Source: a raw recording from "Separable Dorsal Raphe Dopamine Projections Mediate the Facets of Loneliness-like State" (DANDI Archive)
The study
The authors image central amygdala neurons with a head-mounted one-photon miniature microscope in freely moving DAT-Cre mice whose dorsal raphe dopamine neurons express the red-light-gated channel ChrimsonR or tdTomato as control. They ask how this dopamine input and social isolation affect amygdala representation of social and non-social stimuli.

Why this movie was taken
It is one of many sessions, run group-housed with or without red light and after 24 h of isolation. Here male C395 (P135, intermediate rank, ChrimsonR) is group-housed with red light off. Neurons express GCaMP7f (brighter when active), imaged through a GRIN lens. Left: spatially filtered fluorescence. Right: each pixel minus its 25th percentile in this clip, lightly smoothed. An outer ring is the lens rim, which can flicker with motion; dark halos round active cells come from the filter. The clip, 0 to 59.7 s, starts 8.3 min into a 16 min session, by protocol with an unfamiliar juvenile mouse and a new object present under cups. Approach times are not given. The authors band-pass filtered and motion-corrected the movie; each of 200 frames averages 6 raw frames (about 0.3 s). Scale not recorded; orientation may be rotated or mirrored. The excerpt was not chosen for its content.

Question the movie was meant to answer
Which central amygdala neurons change their calcium signal during this period, when and where in the field?

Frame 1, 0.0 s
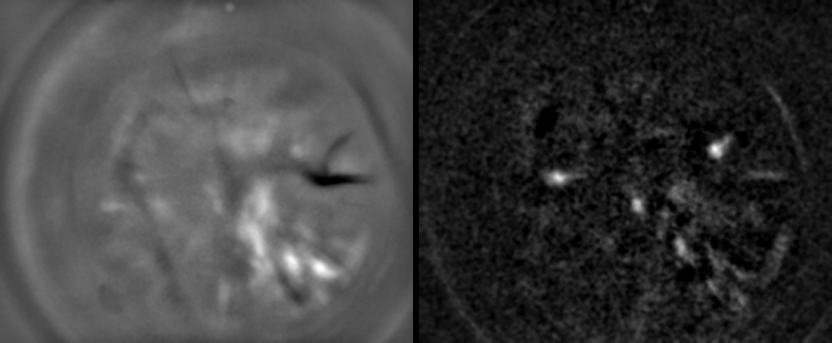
The central amygdala is made up mostly of GABAergic neurons that inhibit one another and project to brainstem, hypothalamic and extended-amygdala targets, so which cells fire together helps shape the response to a salient stimulus. Dorsal raphe dopamine neurons send axons here; in this session their ChrimsonR is not driven, so any dopamine released is the animal's own. Spikes open voltage-gated calcium channels, and GCaMP7f brightens as calcium binds it, outlasting the spikes while calcium is cleared. The clip asks which neurons do this while an unfamiliar juvenile and an object are available, though approach times are unknown.

At this moment activity is sparse. About four compact, cell-sized spots stand above their own low baseline: one beside the branched dark structure, probably a blood vessel absorbing light; one isolated across the field; one near the centre; and one at the edge of the bright cell group. The first has a short extension, possibly a proximal dendrite or a neighbouring cell. The brightest cells of that group barely exceed baseline, so their brightness probably reflects strong expression, steady calcium or focus rather than a new transient. Streaks along the vessel and lens rim more likely reflect slight tissue movement. One frame cannot show whether the four signals are rising or decaying.

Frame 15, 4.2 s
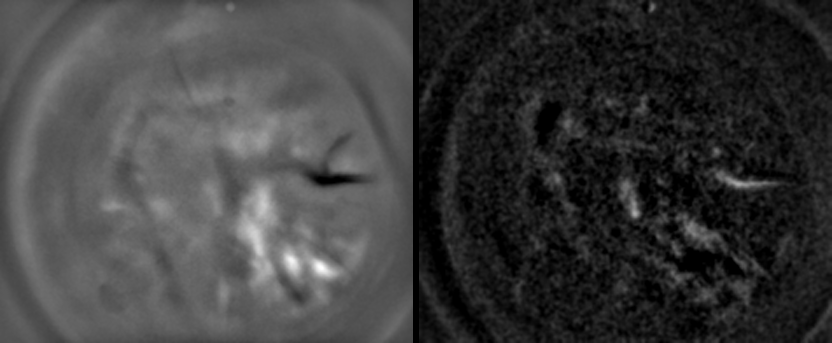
The four active neurons are quieting down, which settles the earlier question: they were on the falling side of transients that began before the clip. The isolated cell loses about half of its signal by 1.5 s and about two-thirds by 2.4 s. The vessel-side cell dims to roughly a quarter of its starting signal by 4.2 s, and the cell at the edge of the bright group holds until about 1.5 s, then falls to about half by 3.6 s. Spiking has probably stopped or slowed, so pumps and exchangers clear calcium and GCaMP7f releases it. The unequal time courses could mean that some cells fired longer, or that they buffer calcium differently; mutual inhibition might contribute but cannot be seen here.

The central cell fades slowly without a clear second rise. The signal there looks elongated at 4.2 s because a second spot has appeared since about 3.6 s, a little more than one cell diameter nearer the vessel, so a neighbour may be starting to fire. The vessel margin and bright group gain paired bright and dark edges at the same moment, so tissue displacement may exaggerate it. Nothing else begins a clear new transient.

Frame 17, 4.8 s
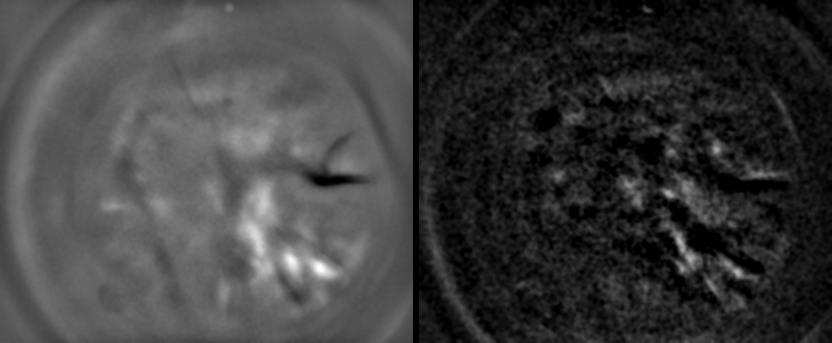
Most of the sudden change is the brain shifting under the lens, not neurons firing. The bright edge of the vessel at 4.2 s nearly vanishes at 4.5 s and returns reversed at 4.8 s, together with paired edges through the bright group, as expected if tissue moved one way and then the other. Animal movement is a likely cause.

The nearly still moment at 4.5 s shows which calcium signals are real. The vessel-side neuron remains a compact spot, slightly clearer than at 4.2 s and still there at 4.8 s, so it probably holds residual calcium or is firing a little again. The central signal also persists, weaker and as two spots about one cell apart, so movement exaggerated it without creating it: the original cell is still clearing calcium, and a neighbour nearer the vessel has probably begun to fire. The bright group shows no convincing shared transient.

Across the field, a dark patch stays below its own baseline even when the tissue is still; a quiet cell or a focus difference could explain it.

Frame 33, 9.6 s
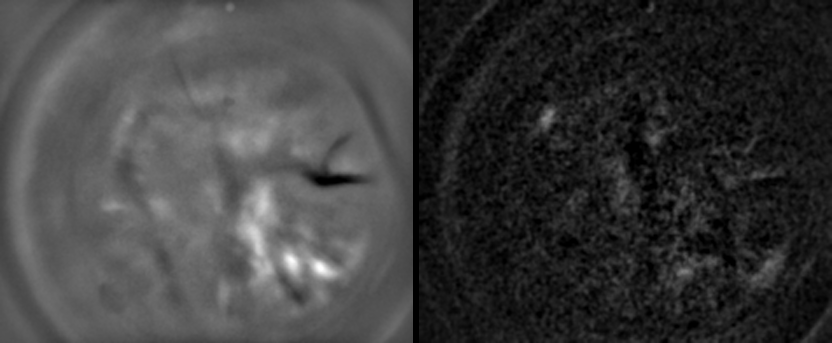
Different neurons become active in overlapping, staggered episodes. The neighbour of the central cell, slightly nearer the vessel, fires: its signal becomes a compact, cell-sized spot at 6.3 s, with little of the earlier paired-edge pattern, and falls by 7.2 s, while the original central cell goes on fading. Another cell beyond it, toward the vessel, is raised from 5.7 s and declines slowly.

The dark patch across the field now looks like a quiet neuron. Its darkness lifts from about 5 s, a spot appears at the same place by 7.2 s, is strong at 8.1 to 8.7 s and fades by 9.6 s, as expected when spikes load calcium that is then cleared. A spot at the lower edge of the bright group follows a similar course, though streaks beside it suggest some movement. An elongated patch near the lens rim rises between about 5 and 6.5 s and persists; it is harder to assign to one cell. The vessel-side neuron sinks toward baseline.

Separate inputs or mutual inhibition could stagger these cells; the movie cannot distinguish them or link them to the juvenile or object.

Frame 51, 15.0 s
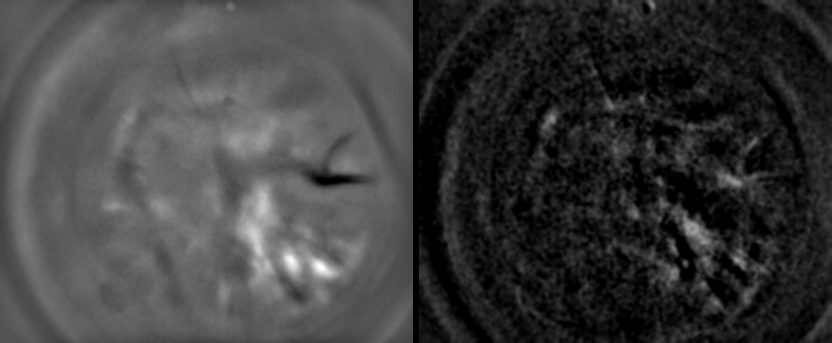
Individual neurons keep taking brief turns, and then tissue movement hides much of the field. At 10.5 s an elongated signal rises at the upper end of the bright group while the vessel edges stay faint, so one or more neurons there probably fired. It is diffuse by 11.4 s and only a trace by 12.3 s, as calcium is cleared. The lower-edge signal also spreads and weakens.

The cell across the field has not finished at 9.6 s: it is still bright, dims at 10.5 s and reaches baseline by 11.4 s. It returns as a compact spot at 13.2 s and is weaker by 15.0 s. A second burst is likely, because the spot is absent at 12.3 s although the rim and vessel have already begun to shift.

From 14.1 to 15.0 s, parallel bright and dark bands cross the bright group while the vessel and rim gain edges. A sustained brain displacement explains this better than joint firing, but could mask transients there.

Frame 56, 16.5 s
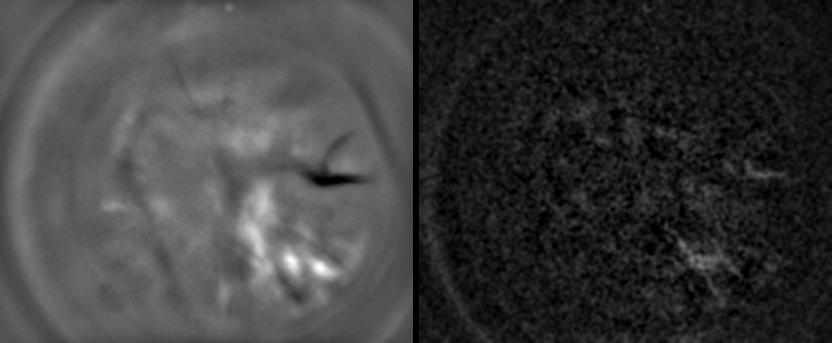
Most of the apparent activity in the bright group disappears as the tissue moves back, so the banded pattern was displacement rather than joint firing. The dark bands, vessel edges and rim weaken together at 15.6 s and are nearly gone by 15.9 s, too abruptly and over too wide an area for many neurons clearing calcium at their own rates. With the field almost still, no large, lasting transient is left in the group.

The cell across the field follows a different course, which supports a real second burst there. Its signal peaked at 13.2 s, before the displacement was greatest, and has declined gradually since: clear at 15.3 s, small at 15.9 and 16.2 s, close to baseline at 16.5 s, as expected of calcium being cleared. Movement probably stretched the spot slightly but did not create it, because a shift of this size changes the smooth tissue there very little.

One other signal may be neuronal. A faint patch low in the bright group survives the still moment and is stronger at 16.5 s in about the same place. A neuron there may be starting to fire, but its branched, streaked shape and the renewed vessel edge leave movement possible.

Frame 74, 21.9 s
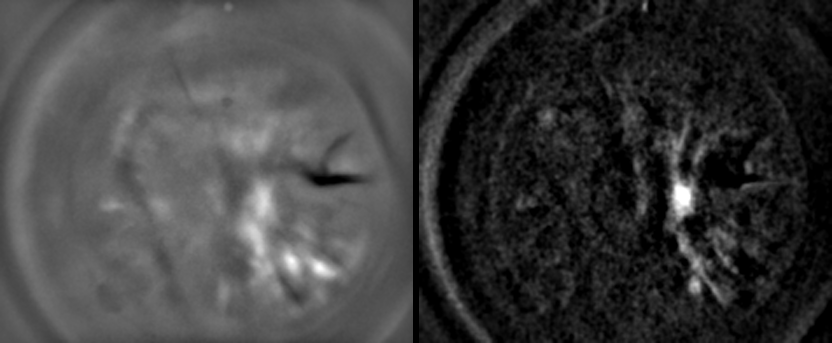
Three neurons in the bright group now fire convincingly, with overlapping but staggered time courses. A lower-edge cell, about one cell diameter from the spot active at 8.4 s, emerges at 18.3 s, is a strong compact spot at 19.2 to 20.1 s, and is still raised but dimmer at 21.9 s, as expected when spiking loads calcium that is slowly cleared. A cell at the group's upper end is diffuse at 19.2 s and compact by 20.1 s. At 21.6 to 21.9 s a more intense spot appears about one cell diameter nearer the vessel, while the first cell is still raised, so a neighbour has probably begun to fire rather than the same cell firing twice. The vessel and rim shift strongly in that last frame, which may broaden the new spot. The first two cells stand out at 19.2 s while the vessel edges are faint, so movement did not create them.

The faint patch I suspected at 16.5 s lies just above the lower cell and strengthens along with it but stays hazy, so it may be neurites, another cell or out-of-focus light rather than that cell's own onset.

Across the field, a patch dark at 20.1 s is a faint spot at 21.9 s; movement leaves that unconfirmed. Shared input could explain the overlap, but one episode cannot show it.

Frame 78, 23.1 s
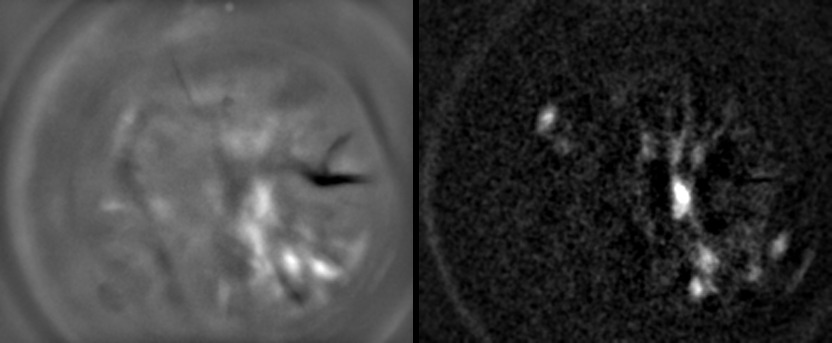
Several neurons are now active together, and the tissue settling back at 23.1 s shows that their signals are real. The rim and vessel edges stay strong to 22.8 s and then fade sharply, yet the second upper cell of the bright group, the one nearer the vessel, remains intense and only slightly narrower. Displacement therefore broadened its 21.9 s spot but did not create it. Thin processes running from it toward the vessel also outlast the shift, so some are probably its dendrites, though displaced edges may add to them. The first upper cell declines beneath it.

The cell across the field brightens gradually from 22.2 s and is clearest once the tissue is still, confirming its transient; a fainter patch beside it may be a neighbour or a process. Near the lens rim, a new spot emerges at 22.8 s and stays at 23.1 s, probably another neuron starting to fire. The lower-edge cell looks brighter again, mainly because the shift that dimmed it has ended, and the haze above it resolves into a separate spot, favouring a second cell.

This is the broadest overlap so far. Shared input or movement-related arousal could explain it, but neither is shown.

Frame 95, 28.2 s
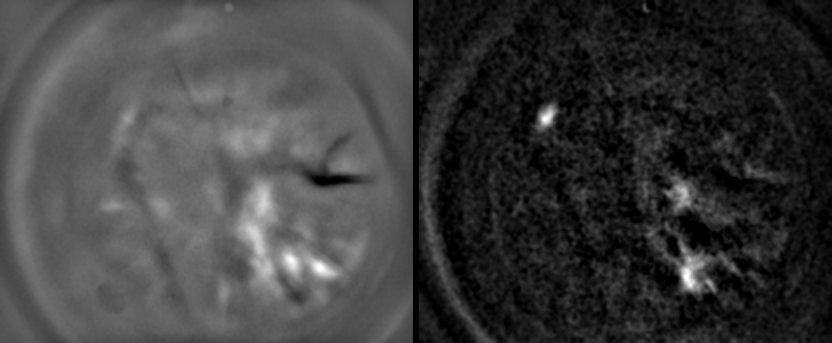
The broad overlap now breaks up, because the neurons leave their active state at different times. The intense upper cell of the bright group fades steadily from 24.0 s to a dim, diffuse patch at 28.2 s, as expected when firing slows and calcium is cleared. The cell across the field instead keeps gaining signal, peaks around 25.8 to 26.4 s, and only then declines, so it probably went on firing after the upper cell had slowed. Any shared input therefore did not set a common duration.

The faint patch beside the far cell becomes a thin extension that is clearest near the cell's peak and fades with it, favouring a dendrite over a neighbouring neuron.

The cell near the lens rim is faint by 24.9 s, and the spot above the lower-edge cell also weakens. The lower-edge signal persists as a two-lobed patch, perhaps two adjacent cells. By 28.2 s a strong spot has appeared beside it, at about the place that was active at 8.4 s. Streaks and stronger rim and vessel edges come with it, but the larger shift at 22.2 s put no signal there, so a neighbour of the lower-edge cell is probably firing.

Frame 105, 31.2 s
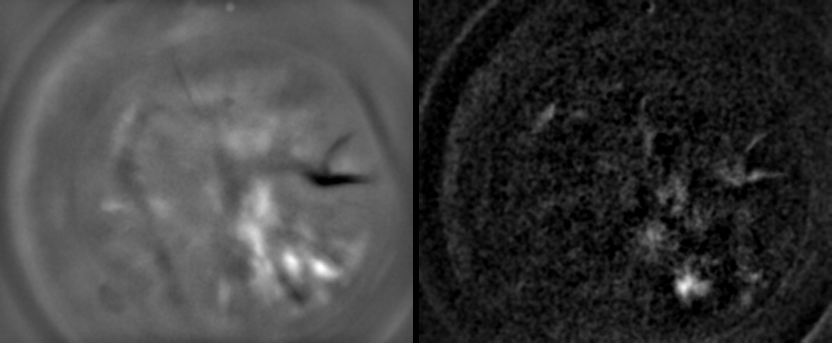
The neighbour of the lower-edge cell did fire. Its signal is an intense, compact spot at 28.8 to 29.1 s although the streaks beside it have largely gone, so movement did not create it. It lies about one cell diameter from the cell that fired at 19.2 s, whose own signal has only slowly declined, and matches the spot active at 8.4 s, so a different neuron has probably fired again. It then dims, and at 31.2 s the strongest signal sits just below it, possibly a further adjacent cell, though the tissue shifts in that frame.

The cell across the field fades gradually to a thin trace, about five seconds after its peak. In other neurons GCaMP7f decays in about a second or less after brief firing, so spiking here probably tapered off rather than stopping at once, although a large calcium load or strong buffering could also slow the decline. The upper cell sinks to diffuse haze.

A faint patch along the flank of the bright group persists from 29.7 s, including when the streaks are weak, so weak or out-of-focus activity is possible. The vessel branches and rim at 31.2 s mark another tissue shift, not new firing.

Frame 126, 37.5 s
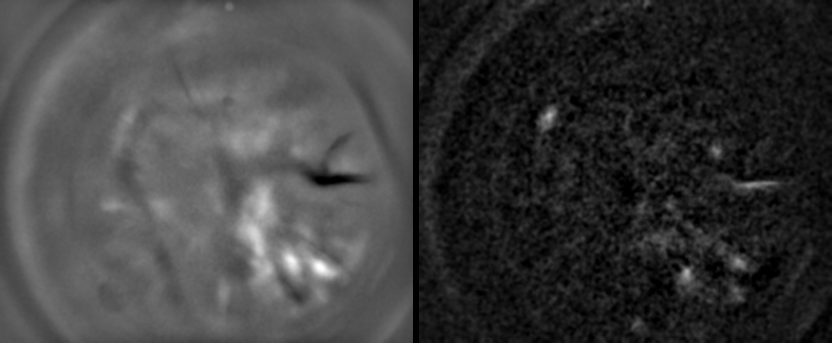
A new, staggered bout of firing recruits cells from earlier episodes. The vessel-side neuron, apparently the one active at the start, goes from a faint spot at 32.4 s to intense and compact at 33.3 s, then fades steadily to a small remnant by 37.5 s, as expected when a burst loads calcium quickly and slower clearance, perhaps with some continued spiking, follows. The cell across the field is barely visible at 33.3 s but strong at 34.2 to 35.4 s, so it joins later and then declines. At 34.2 s the vessel edges are nearly absent, so movement did not create these signals.

Two adjacent spots near the lens rim also emerge and persist, suggesting two neurons. One rises within about 0.3 s of the vessel-side cell, the other about a second later. The lower-edge signals fade, and by 35.4 s a compact spot stands slightly above them, at the place active at 8.4 and 28.8 s, so that neuron has probably fired a third time. The flank patch weakens.

Shared input could recruit these cells with different delays, but mutual inhibition or coincidence would also fit. The vessel line at 37.5 s is renewed displacement.

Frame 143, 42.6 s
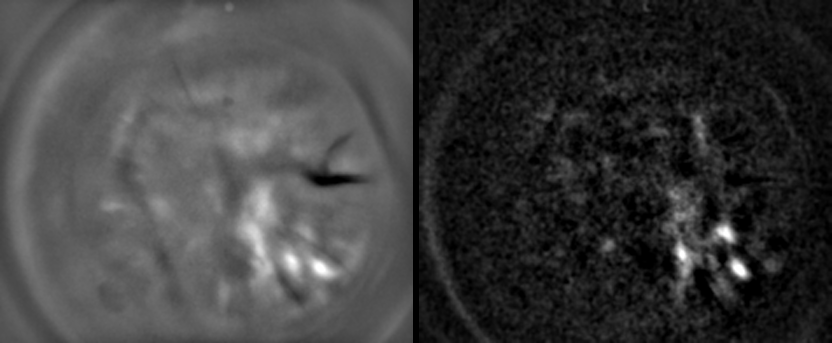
The bout that began around 33 s winds down, but other neurons take over. The cell across the field dims through 39.3 s and is lost by about 40.2 s, some five seconds after its peak, repeating its earlier slow decline. The vessel-side remnant and the lower spots also fade. Meanwhile an isolated cell just outside the bright group, on the flank away from the rim, fires: its spot emerges at 38.4 s, peaks at 39.0 s, partly fades, rises again to a sharper peak at 41.7 s and dims by 42.6 s, as expected of two bursts. A diffuse patch on the rim-facing side of the group appears within about half a second at 39.3 to 39.6 s, where one rose at 5 to 6.5 s, so an out-of-focus neuron has probably fired again.

At 42.3 to 42.6 s, three intense spots appear almost together in the bright group, one of them where a spot near the rim rose at 33 s. The vessel edges are nearly neutral and the tissue moves little in these frames, and a small shift could not brighten the two rim-side spots this much. Those two cells have therefore very probably fired together; the third is likely, though it lies beside sharper structure. Shared input could explain such close onsets, but the movie does not show it.

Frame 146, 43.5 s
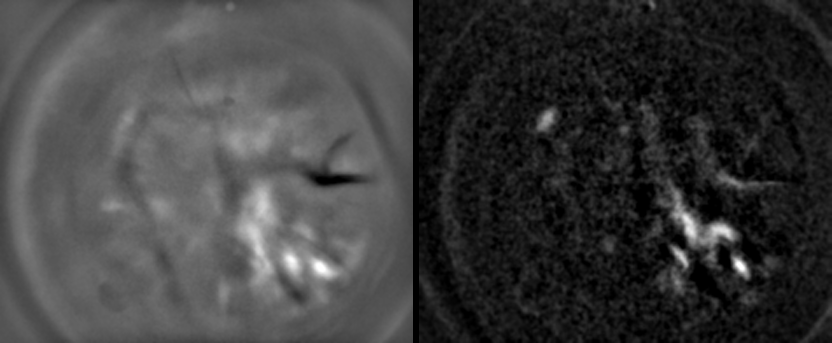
The cell across the field begins another transient. It is barely above baseline at 42.6 s, then brightens in each frame to a compact, cell-sized spot at 43.5 s, as expected when spiking loads calcium over several hundred milliseconds. The spot lies at the same place, well within one cell diameter, as the cell's earlier transients, and a shift of this size would barely change the tissue there, so movement did not create it.

In the bright group, calcium signals and displacement are now mixed. The two rim-side spots that appeared by 42.6 s stay intense through 43.5 s, as expected while their calcium is high. The vessel edge goes from dark through nearly neutral at 42.9 s to bright, so the tissue starts to move after those signals rose. That movement probably helps thin the third, lower spot to a sliver and join the spot nearer the vessel to a new band as an arc. Added firing in the arc remains unproven.

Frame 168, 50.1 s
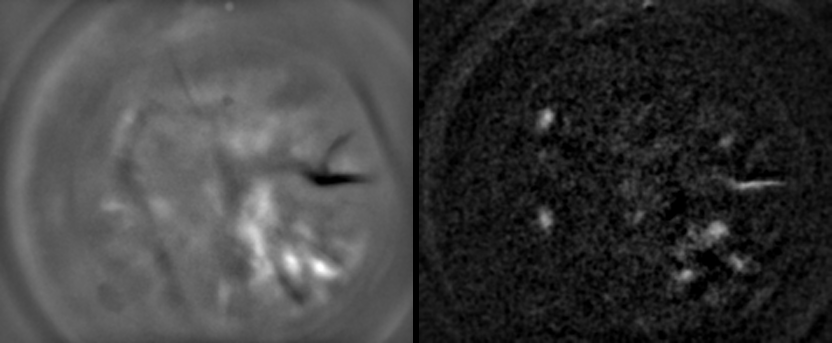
Two neurons well away from the bright group now fire in overlapping but staggered episodes. The upper is the cell across the field, in the transient that began at 43.5 s: it strengthens to a plateau at about 44.7 to 46.8 s, then declines. A second compact spot, between it and the lower part of the field, is faint at 45.6 s, strong at 46.8 to 48.0 s and weaker by 48.9 s. Both survive at 50.1 s as the surrounding bands fade, which supports real calcium transients. Signals lasting this long suggest repeated spiking, or slow calcium clearance. The faint arc between them follows a dark line and is more likely a shifted edge than a connecting process. A cell across the vessel from the bright group behaves differently: it flares at 45.0 s and loses half its signal in about 0.6 s, as expected after a brief burst.

In the bright group, displacement persists until 48.9 s and then eases, but the two rim-side spots decline over several seconds instead of collapsing, so most of their signal since 42.6 s was probably calcium. Movement accounts better for the bands and sliver around them. Three modest spots remain at 50.1 s, including a newly compact one low in the group; some firing there is plausible, but the vessel edge has not disappeared.

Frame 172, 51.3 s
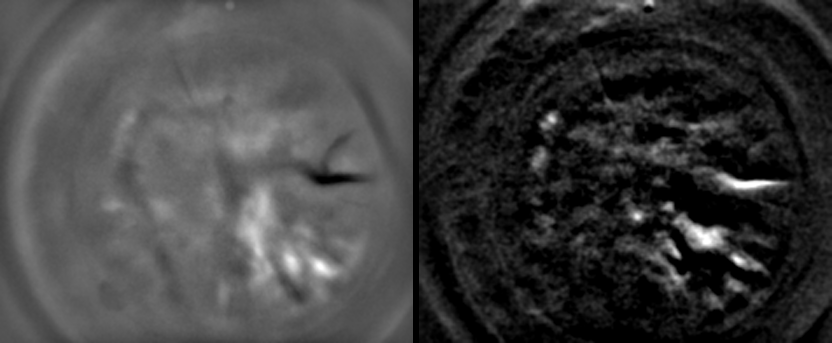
The stillest moments, at 50.4 and 50.7 s, strengthen the case for real calcium signals in the bright group before the brain shifts again. The vessel edge is faint then, yet the upper and flank spots stay compact, as expected if neurons there are still firing modestly or clearing calcium. The lowest spot weakens and breaks up by 50.7 s, so that cell may be going quiet, or the spot may have been partly displacement.

From 51.0 s the vessel edge, lens rim and bands across the group intensify together, which tissue movement explains better than joint firing. A compact central spot sharpens at the same time, where a faint patch lay at 50.1 s. A neuron could be starting to fire, but the timing leaves displacement likely.

Of the two distant neurons, the upper one remains visible throughout. The lower one dims and is almost lost by 51.3 s, probably through continuing calcium clearance, though the shift may hasten its disappearance. The new patch beneath the upper cell lies along a dark line and is more likely a moved edge.

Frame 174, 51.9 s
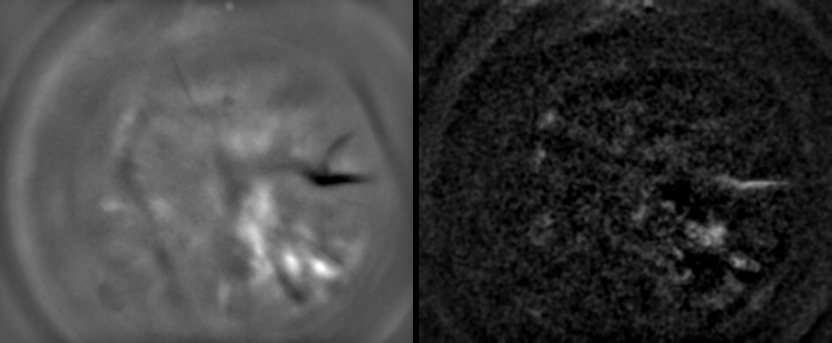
The tissue largely settles back within one frame, at 51.6 s, showing that movement produced most of the surge at 51.3 s. The vessel edge dims, the bands across the bright group collapse and the rim flattens together, far faster and more widely than many neurons could clear calcium. The compact central spot vanishes too and returns only as a faint smudge at 51.9 s, so the suspected new firing there is not supported.

A diffuse patch on the vessel-facing side of the bright group and a smaller elongated one lower down remain. Modest activity or lingering calcium is possible, but the remaining vessel edge and the dark borders mean that the tissue is not fully back in place.

The upper distant neuron keeps a weak, compact signal, probably as its long transient decays. The lower one is faintly visible again at 51.6 s, so displacement had helped hide it at 51.3 s, and it fades by 51.9 s. The patch between them shrinks to a sliver, as expected of a moved edge.

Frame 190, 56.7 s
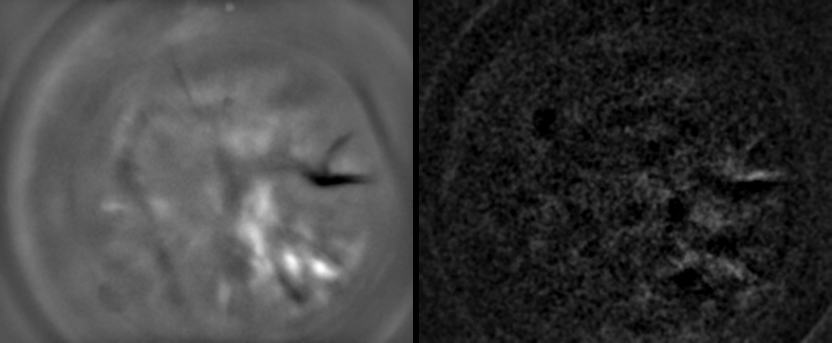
The population is largely quiet once the brain settles again. A renewed displacement intensifies the vessel edge, rim and bands across the bright group together through 53.4 s, then nearly all of it collapses by 54.3 s, too fast and too widely for calcium clearance. A faint, diffuse patch on the vessel-facing side of the group outlasts it and slowly weakens to 56.7 s, as expected of the last calcium from the transient that began there at 42.6 s. The isolated cell that was active at 39 to 42 s brightens weakly and briefly at 56.1 s.

The two distant neurons fade on their own course. The upper one, the cell across the field, declines smoothly through 54.3 s with no step when the tissue settles, and continues down until a round, cell-sized dark spot marks its position at 56.7 s, as at the start of the clip. The cell is still brighter than the tissue around it there. It has been active for most of the minute, so the baseline subtracted from it sits above its resting level, and the dark spot most simply means that its firing has stopped and its calcium has returned to rest. Inhibition could have stopped the firing, but nothing here requires it. The faint new streaks low in the bright group may be movement, since the vessel edge has returned.

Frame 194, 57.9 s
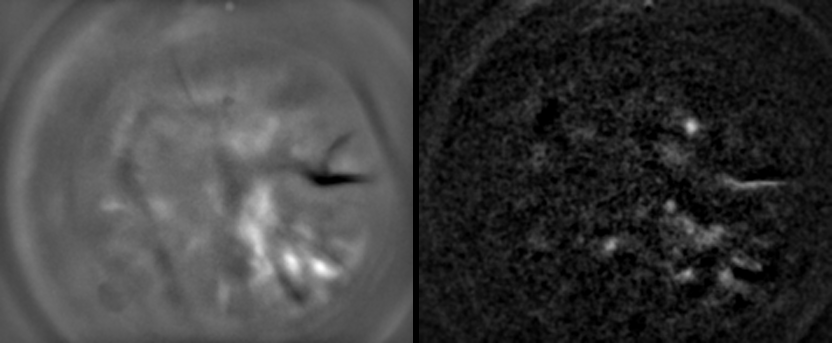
Several neurons become active almost together, right after a quiet moment. At 57.3 s the tissue is nearly still and the bright group shows almost nothing. The cell across the vessel from that group, which flared at 45.0 s, is only a faint patch then, an intense compact spot by 57.6 s and slightly dimmer at 57.9 s. Its shape and place hold while the surrounding pattern changes, as expected when a short burst loads calcium that then begins to clear. The isolated cell between the bright group and the distant cells, active earlier at 39 to 42 s, rises later and is stronger at 57.9 s, so onsets may be staggered.

In the bright group, several modest spots appear at 57.6 s and persist, so some joint firing is plausible. However, the vertical band at 57.6 s suggests a sideways shift, and by 57.9 s the vessel edge is back. Shared input or movement-related arousal could explain the overlap.

The dark spot survives the still moment, as expected of a neuron at rest rather than of displacement.

